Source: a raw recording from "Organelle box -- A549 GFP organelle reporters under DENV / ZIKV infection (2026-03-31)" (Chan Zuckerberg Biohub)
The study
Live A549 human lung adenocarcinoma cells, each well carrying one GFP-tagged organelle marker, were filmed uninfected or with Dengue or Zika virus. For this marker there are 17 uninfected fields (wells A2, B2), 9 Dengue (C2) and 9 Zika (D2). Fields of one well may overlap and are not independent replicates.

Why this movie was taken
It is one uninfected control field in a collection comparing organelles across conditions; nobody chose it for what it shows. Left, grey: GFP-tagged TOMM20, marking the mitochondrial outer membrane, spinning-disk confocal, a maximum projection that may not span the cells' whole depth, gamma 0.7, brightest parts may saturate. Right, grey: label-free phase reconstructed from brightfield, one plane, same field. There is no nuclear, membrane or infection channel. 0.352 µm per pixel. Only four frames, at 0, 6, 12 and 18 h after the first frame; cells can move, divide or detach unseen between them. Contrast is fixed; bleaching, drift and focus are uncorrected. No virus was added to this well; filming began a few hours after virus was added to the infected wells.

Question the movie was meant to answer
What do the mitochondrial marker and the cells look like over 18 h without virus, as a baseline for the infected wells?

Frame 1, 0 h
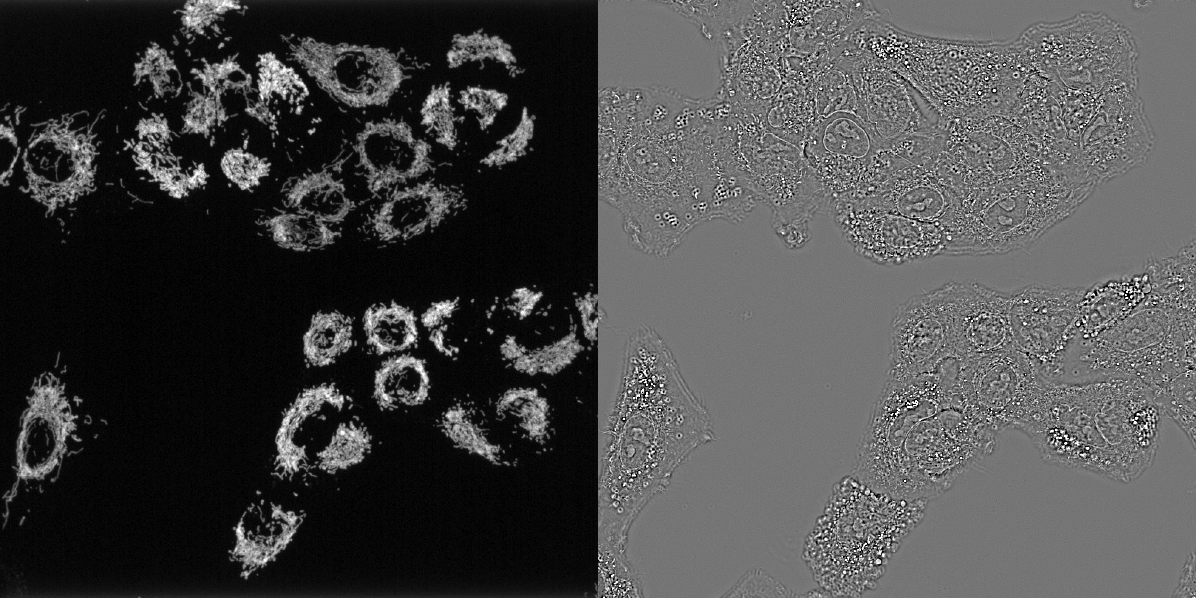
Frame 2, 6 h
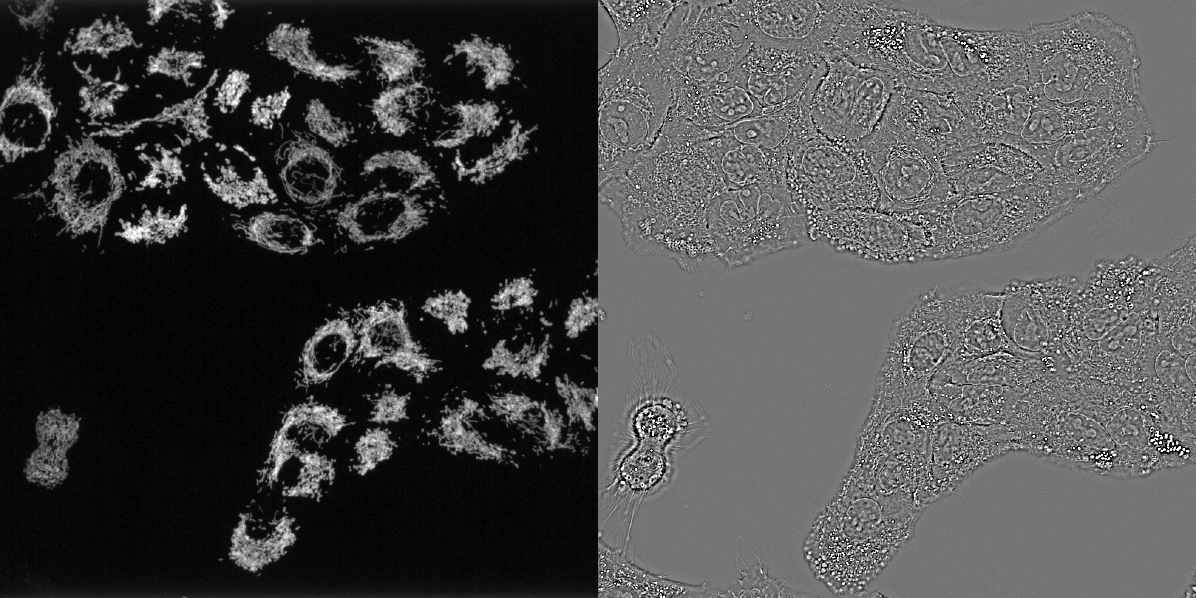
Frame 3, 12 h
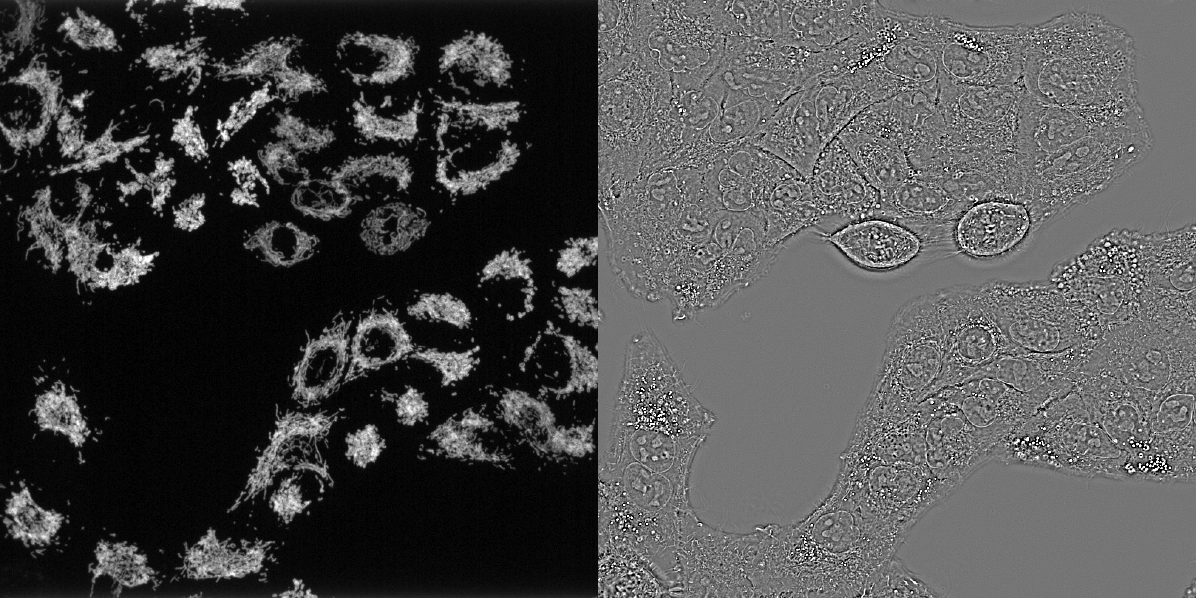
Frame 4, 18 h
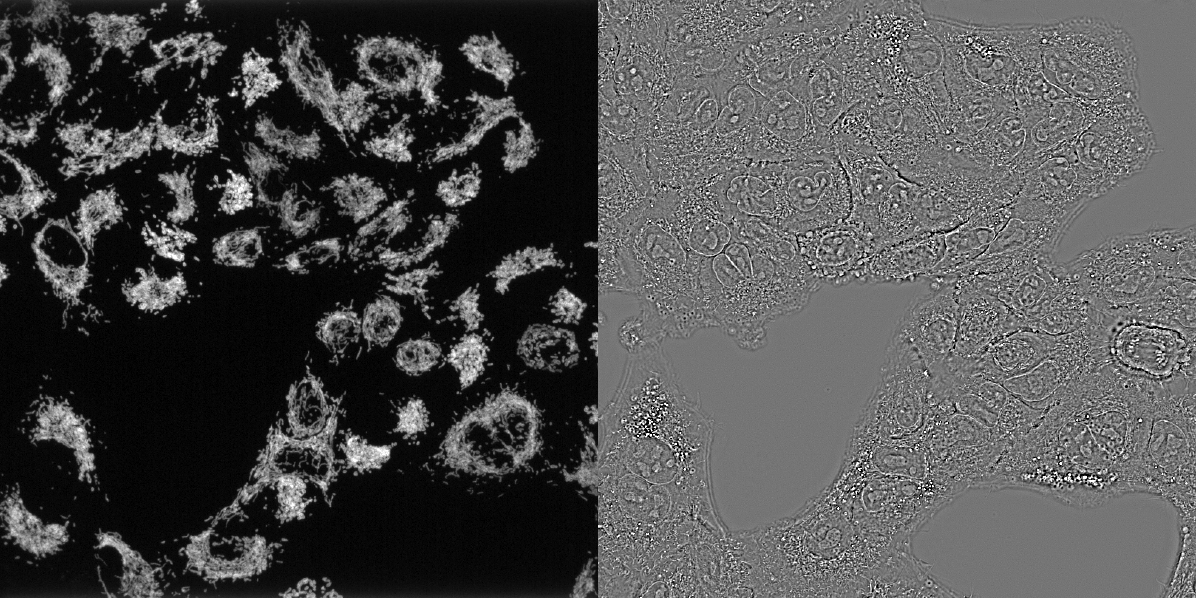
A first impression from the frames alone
Mitochondrial phenotype may run in cell families: a bright beadlike state seems to pass to both presumed daughters. Neighbouring cells in the same medium hold contrasting networks: bright, short, thick mitochondria or dim, thin, long filaments. At 0 h a bright beadlike cell lies in the region where, at 6 h, one thick-edged phase outline encloses two nuclei beside two compact bright beadlike masses. Two bright beadlike masses are still close together there at 12 h. The dim filamentous cells at the lower margin are followed by dim cells that round up at 12 h, and several dim threadlike networks occupy that margin at 18 h. If the lineages are right, mitosis does not reset the network to a common state. Tag dose, a subclone, or an inherited fission/fusion or metabolic state could carry the difference. In other work, overexpressing outer-membrane proteins can make mitochondria cluster or fragment, so expression of the tag could itself cause the beadlike class. Lineage is inferred across 6 h gaps.

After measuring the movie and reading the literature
Presumed sisters match in brightness; inherited shape unproven
In all 13 presumed sister pairs examined, the mitochondrial tag was more alike in brightness than in a typical unrelated cell, which is ordinary carry-over through division, but inheritance of bead or thread shape is untested, and the one division caught in the act gave two compact daughters from a thread-like mother.

What is not shown comes first. The claim that mitochondrial shape runs in families needs lineages, a reliable shape measure and an untagged control. None is available. Only one family was caught dividing in telophase; the rest are inferred across 6 h gaps. The shape indices fail a basic check: two halves of one cell barely agree on them (r 0.15 and 0.10, against 0.79 for brightness). Their lack of sister similarity is therefore uninformative.

The one division caught in the act runs against strict inheritance. A thread-like cell at lower left becomes a dumbbell at 6 h and two compact daughters by 12 h, still compact at 18 h. The sisters match each other, not the mother. This fits remodelling around mitosis (PMC8595210) and shared age. A second family, from a large thread-like cell, stays mostly thread-like.

The contrast the first reader saw is real. Bright bead-like cells adjoin dim thread-like ones in all four frames, but brightness is a continuum in 4 of 4 uninfected movies, and brightness predicts beadedness only weakly. The bright pair at 6 h is also real, inside one outline with two probable nuclei, with a bright probable mother.

What presumed sisters share most clearly is tag brightness. At first measurement, 13 of 13 presumed pairs from four movies were closer than the median other cell, with a mean gap of 0.021 against 0.104. Seven pairs chosen mainly by phase or position gave 0.023 against 0.093. Several measurements narrow this. Integrated signal matched in only 8 of 13. In four families followed to 18 h the mean gap rose from 0.028 to 0.070, and the P3 pair was then less alike than a typical unrelated cell. Daughters were brighter than mothers in 4 of 4 families, and close segments in general are somewhat alike, although less than the presumed sisters.

The maximum projection could contribute: sisters of similar height and spread may match in projected brightness, and stacked mitochondria look brighter and thicker. Saturation is negligible.

Cause is untested. Carry-over of protein and expression state is the plain explanation, and sister likeness that fades with time is documented in PMC6418128. What is left as new is only the same pattern for this reporter in 13 presumed A549 pairs. The record reports none of this.

Verdict: contrast and bright pair confirmed; a brightness match in 13 presumed pairs supported but ordinary; inherited shape unproven. Filming every few minutes with a nuclear marker, plus untagged cells, would decide it.

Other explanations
1. Inherited fission/fusion or metabolic state (finder's reading): about 8%. For: the bright pair resembles its probable mother (1 family); contrast texture is closer in 7 pairs (0.071 against 0.171 random, p=0.003; p=0.03 against nearest cells), but not significantly in all 13 (p=0.07), and contrast is partly a brightness measure. Against: the telophase family changed shape; the rest is untested because shape indices are unreliable.
2. Shared cell-cycle age, so sisters are both recently divided and compact: plausible contributor (about 50%); untested, no cell-cycle channel.
3. Tag dose causing beads: about 15% to contribute. Intensity to blob rho is only 0.15 to 0.25, and an untagged control is absent.
4. Shared place or crowding: cannot be excluded as a part cause. Close segments are somewhat alike, but less so than presumed sisters (0.021).
5. Imaging: the maximum projection mixes tag density with depth and stacking. Sisters of similar height and spread could match in projected brightness without sharing tag level, and thick stacked mitochondria can look bright and bead-like. This could produce part of both the brightness match and the bead look; no 3D data here. Saturation (under 0.05% of pixels) cannot produce it; shading is disfavoured because bright and dim cells adjoin. Six-hour sampling can produce false families.

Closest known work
NEAREST, opened: PMC6418128 (passages): sister cells are strongly correlated in transcriptional activity, which passes from mother to daughter, with similarity decaying over time; it also cites protein memory of 1 to 3 cell cycles in H1299 lung carcinoma cells. Same: sister likeness, fading with time. Differs: transcriptional reporters in mouse ES cells filmed every 5 min. Left as new: only that GFP-TOMM20 in A549 seems to follow this, in 13 presumed pairs.
PMC3001896 (passages): mitochondrial mass is split unevenly between daughters in ECV304 cells. Consistent with integrated signal here matching in only 8 of 13; differs in measuring mass at telophase.
PMC8595210 (review, passages): mitochondria fragment in mitosis and re-form networks; in neural progenitors post-mitotic fusion or fission goes with fate. Differs: no family-wise shape in A549.
PMC8301041 (passages): Tom20 gradients within Vero cells form after division; not between families.
PMC5785974 (passages): sister HeLa cells die at similar times and mitochondrial content varies; no shape inheritance in the passages read.
PMC9707766 (passages): overexpressed TOM20; the passages read do not show a bead-like class.
PMC4441460, PMC3542011 (abstracts only): cell-cycle changes of mitochondrial shape.

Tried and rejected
My first draft said near neighbours are no more alike than random cells. That held only for cells around the sisters; a field-wide test shows segments within 40 to 70 px are somewhat more alike in 4 of 4 movies, so the claim is withdrawn. Automatic segmentation cuts some cells; only named cells were merged by hand. Branch length, width and the first coherence measure did not clearly separate the looks. Blob index separates chosen extremes but fails split-half. Two-class mixture rejected. Two scripts failed and were rerun (end of). Field-scale pairs of mitotic cells were not compared because rounding dims the projection. Infected movies were not measured.

